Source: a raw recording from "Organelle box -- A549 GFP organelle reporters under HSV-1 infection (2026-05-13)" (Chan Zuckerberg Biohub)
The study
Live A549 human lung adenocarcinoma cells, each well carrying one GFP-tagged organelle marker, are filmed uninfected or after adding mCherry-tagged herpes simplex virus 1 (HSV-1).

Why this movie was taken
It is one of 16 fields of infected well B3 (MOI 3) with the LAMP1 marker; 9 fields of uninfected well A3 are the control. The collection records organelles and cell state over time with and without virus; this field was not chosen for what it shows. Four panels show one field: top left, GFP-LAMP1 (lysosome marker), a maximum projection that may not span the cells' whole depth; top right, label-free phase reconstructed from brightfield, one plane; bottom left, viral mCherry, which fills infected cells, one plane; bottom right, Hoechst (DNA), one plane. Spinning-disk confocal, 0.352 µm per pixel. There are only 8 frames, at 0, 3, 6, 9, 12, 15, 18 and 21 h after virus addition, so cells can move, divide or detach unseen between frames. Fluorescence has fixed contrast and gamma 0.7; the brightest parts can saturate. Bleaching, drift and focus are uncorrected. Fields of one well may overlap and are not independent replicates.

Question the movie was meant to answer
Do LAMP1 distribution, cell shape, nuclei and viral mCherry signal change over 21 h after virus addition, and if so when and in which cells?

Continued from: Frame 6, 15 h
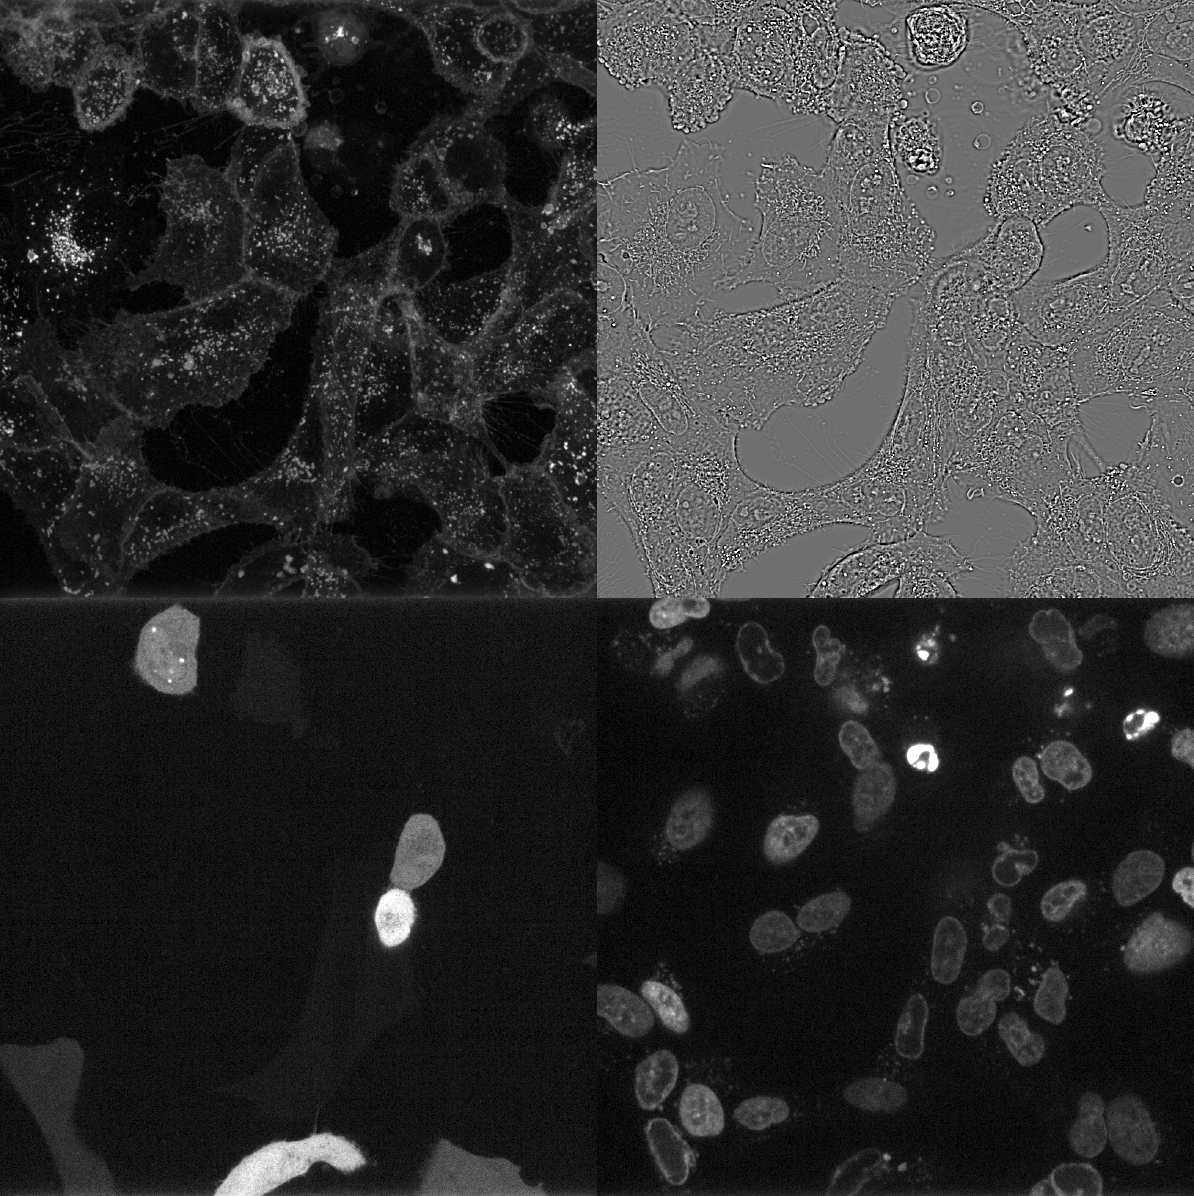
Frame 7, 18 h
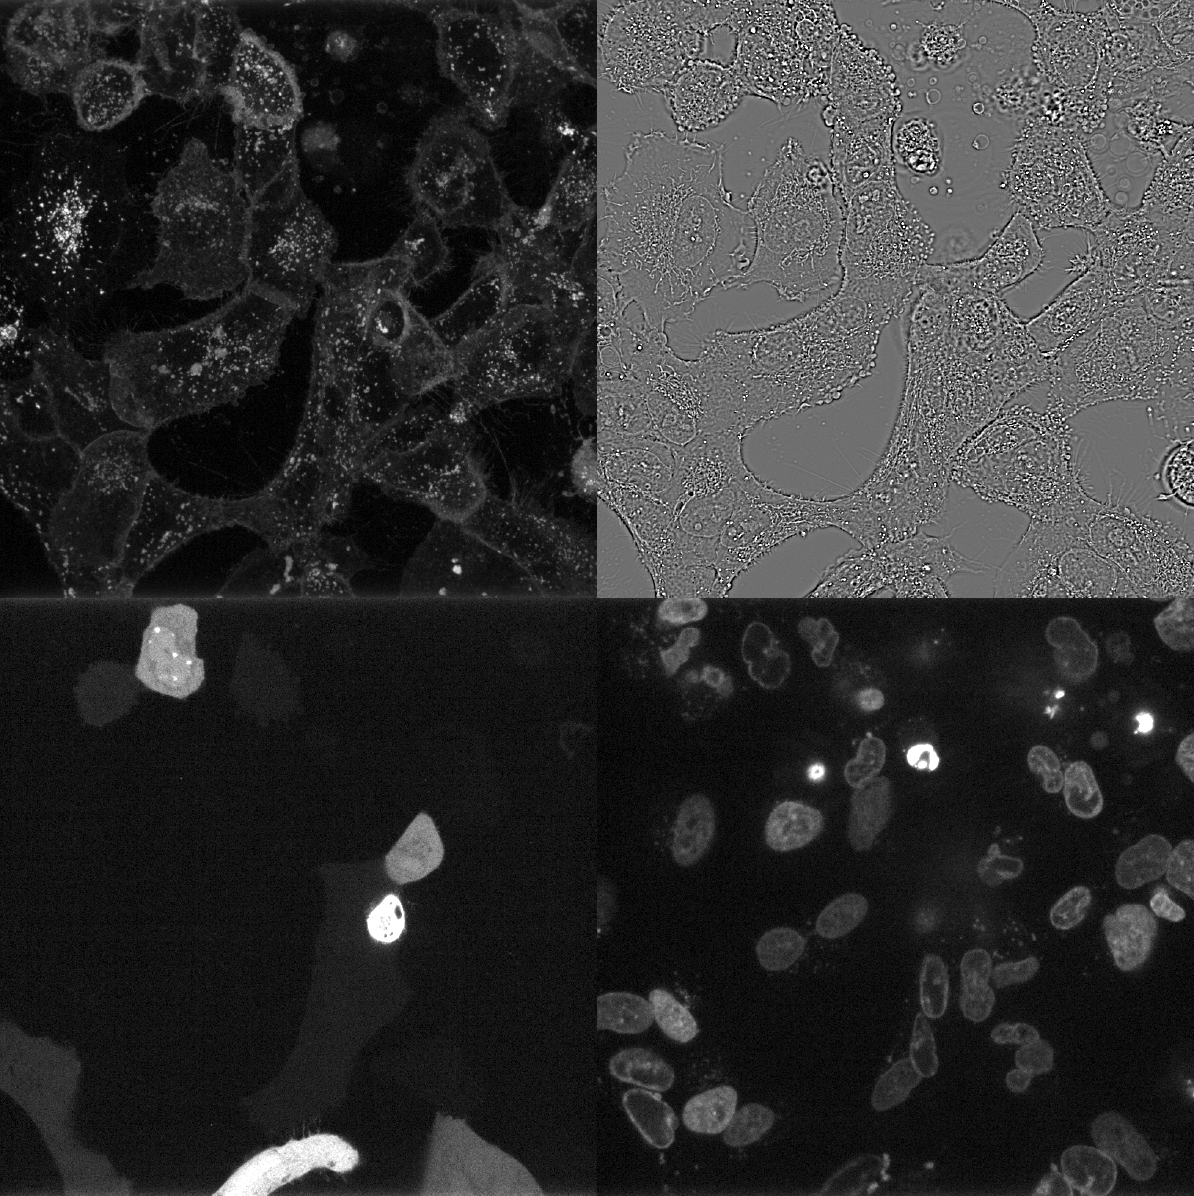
Infection is now advancing more by deepening in cells already positive than by recruiting new ones. Nine cells are clearly mCherry-positive, the one clear addition being a rounded cell touching the top-left positive cell. Trace signal also appears in a cell between the long area and the bottom-right positive cell, and around rimmed nuclei above the pair. These contacts fit local spread but do not prove it. The long area below the pair has brightened, and the band between its two strips has filled to the same level around at least two rim-like nuclei, so it could be multinucleate, perhaps through virus-driven fusion, or still overlapping cells.

The pair's lower cell has saturated, shrunk by about a quarter and now contains mCherry-free holes, probably vacuoles; its nucleus has left the plane or lost its staining. Its lysosomes have gathered into a compact mass, and the upper cell keeps its cluster, so inward collection persists in both. Enlarged LAMP1 bodies remain in both bottom cells and in the large mCherry-negative cell; the brightest cell leaves fine fibres at its margin.

Death continues. The condensed cell near the right edge has broken into vesicles around a shrunken chromatin mass, and one upper-centre rounded cell has shrunk to granular remains. A small, newly condensed mCherry-negative body sits against a broad cell left of centre.

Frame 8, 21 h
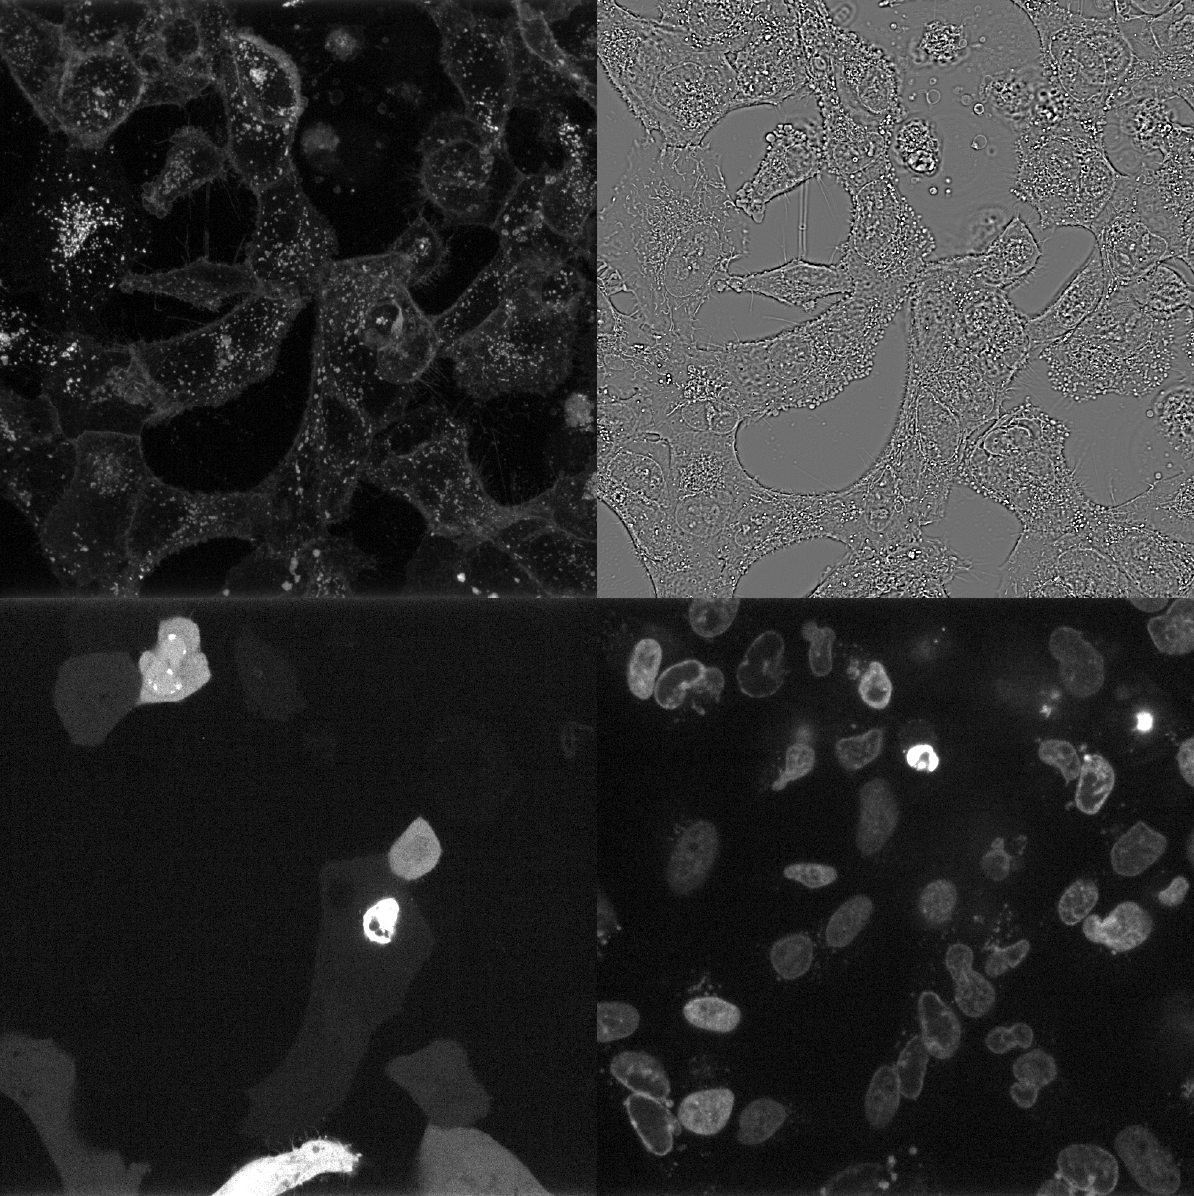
Uninfected and infected programmes now run side by side: a mCherry-negative cell has probably divided while virus strengthens in others. Where one broad cell with a single large nucleus lay in the left-centre at 18 h, two smaller cells now face each other across bare substrate, each with one nucleus and joined by straight, fine fibres. Each nucleus holds roughly half the former Hoechst signal, as division predicts. Mitosis was unseen, but proliferation suggests this cell was not deeply infected, since HSV-1 is known to block the cell cycle.

About twelve cells carry mCherry, two of them only faintly, at the top edge and above the pair. The cell between the long area and the bottom-right positive cell has gone from a trace to clearly positive, again fitting local spread. The rounded cell touching the top-left positive cell has flattened, exposing a Hoechst-rimmed nucleus. The pair's lower cell has enlarged voids, and the brightest bottom cell's edge is ragged and fibre-fringed, suggesting late damage. A nucleus now in focus within the long area excludes mCherry, unlike its neighbours, favouring overlap there over fusion.

Most lysosomes remain scattered, but the LAMP1-rich cell has gathered many into one compact mass beside its nucleus, with mCherry enriched there, perhaps reporter or virus taken into lysosomes. The pair also keeps its clusters.

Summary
A549 cells form a motile epithelial sheet in which most lysosomes stay as scattered LAMP1 puncta. HSV-1 turns infected cells toward viral expression and, as is known from other work, replicates in the nucleus. Through 6 h the cells crawled and rearranged their gaps; the LAMP1-rich cell alone showed a trace of mCherry at 6 h. Five of roughly 45 cells were positive at 9 h, about seven at 12 h, eight at 15 h, nine clearly at 18 h with traces in others, and about twelve at 21 h. Many positive nuclei became hollow with Hoechst rims, consistent with replication compartments pushing chromatin outward. Some infected cells contracted, brightened sharply, gathered their lysosomes or formed voids; others stayed spread and faint. Bare substrate grew from roughly 3% of the field at 6 h to 13% by 21 h. A few rounded cells with condensed chromatin died without clear mCherry, but one at the right edge had a rimmed nucleus and an mCherry-positive neighbour first. One mCherry-negative cell probably divided between 18 and 21 h. Infection was therefore staggered, beside ordinary migration, death and proliferation.

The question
The movie answers partly. Viral mCherry clearly changes, from none at 0–3 h and one trace at 6 h to a rising minority of cells at 9–21 h. Nuclei change in many of these cells, best at 12, 15 and 21 h; mild rims also occur in about a tenth of uninfected nuclei, so only strongly hollow ones count. LAMP1 changes are limited to some cells: enlarged bodies in the brightest bottom cell from 12 h and the bottom-right cell from 15 h, and lasting compact clusters in the pair (upper cell from 12 h, lower by 18 h) and the LAMP1-rich cell at 21 h. Large bodies also arise in one mCherry-negative cell. General dimming of LAMP1 occurs without virus too. Three uninfected fields had less bare substrate at 21 h than at the start, while this field and another infected field opened up from 9–12 h, so net retraction accompanies infection even though mCherry-negative cells border many gaps. These fields come from only one well each.

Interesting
1. Hollow nuclei may precede the reporter. The bottom cell's nucleus was already hollow at 6 h and became mCherry-positive by 9 h; two others were dim or patchy at 9 h, then positive at 12 h. Early replication could precede detectable reporter. Moderately sure; ICP4 or ICP8 staining with 30-minute z-stacks would test it.

2. New positives often touch established ones: the top-left neighbour, the long area and the cell beside the bottom-right positive. Only about a quarter became positive despite MOI 3, suggesting a low effective dose followed by local spread. Low to moderate confidence, as delayed independent infection fits. Neutralising antibody, acyclovir and spatial statistics across wells could separate these.

3. mCherry puncta may have two origins. In the top-left cell they lie at the nucleus from 15 h without LAMP1, fitting nuclear viral assemblies; in the LAMP1-rich cell at 21 h mCherry is enriched at a lysosome mass. Hoechst over lysosomes is probably dye retention, since uninfected cells show it too. Low to moderate confidence; capsid staining, lysosomal pH and protease probes, and electron microscopy could distinguish them.

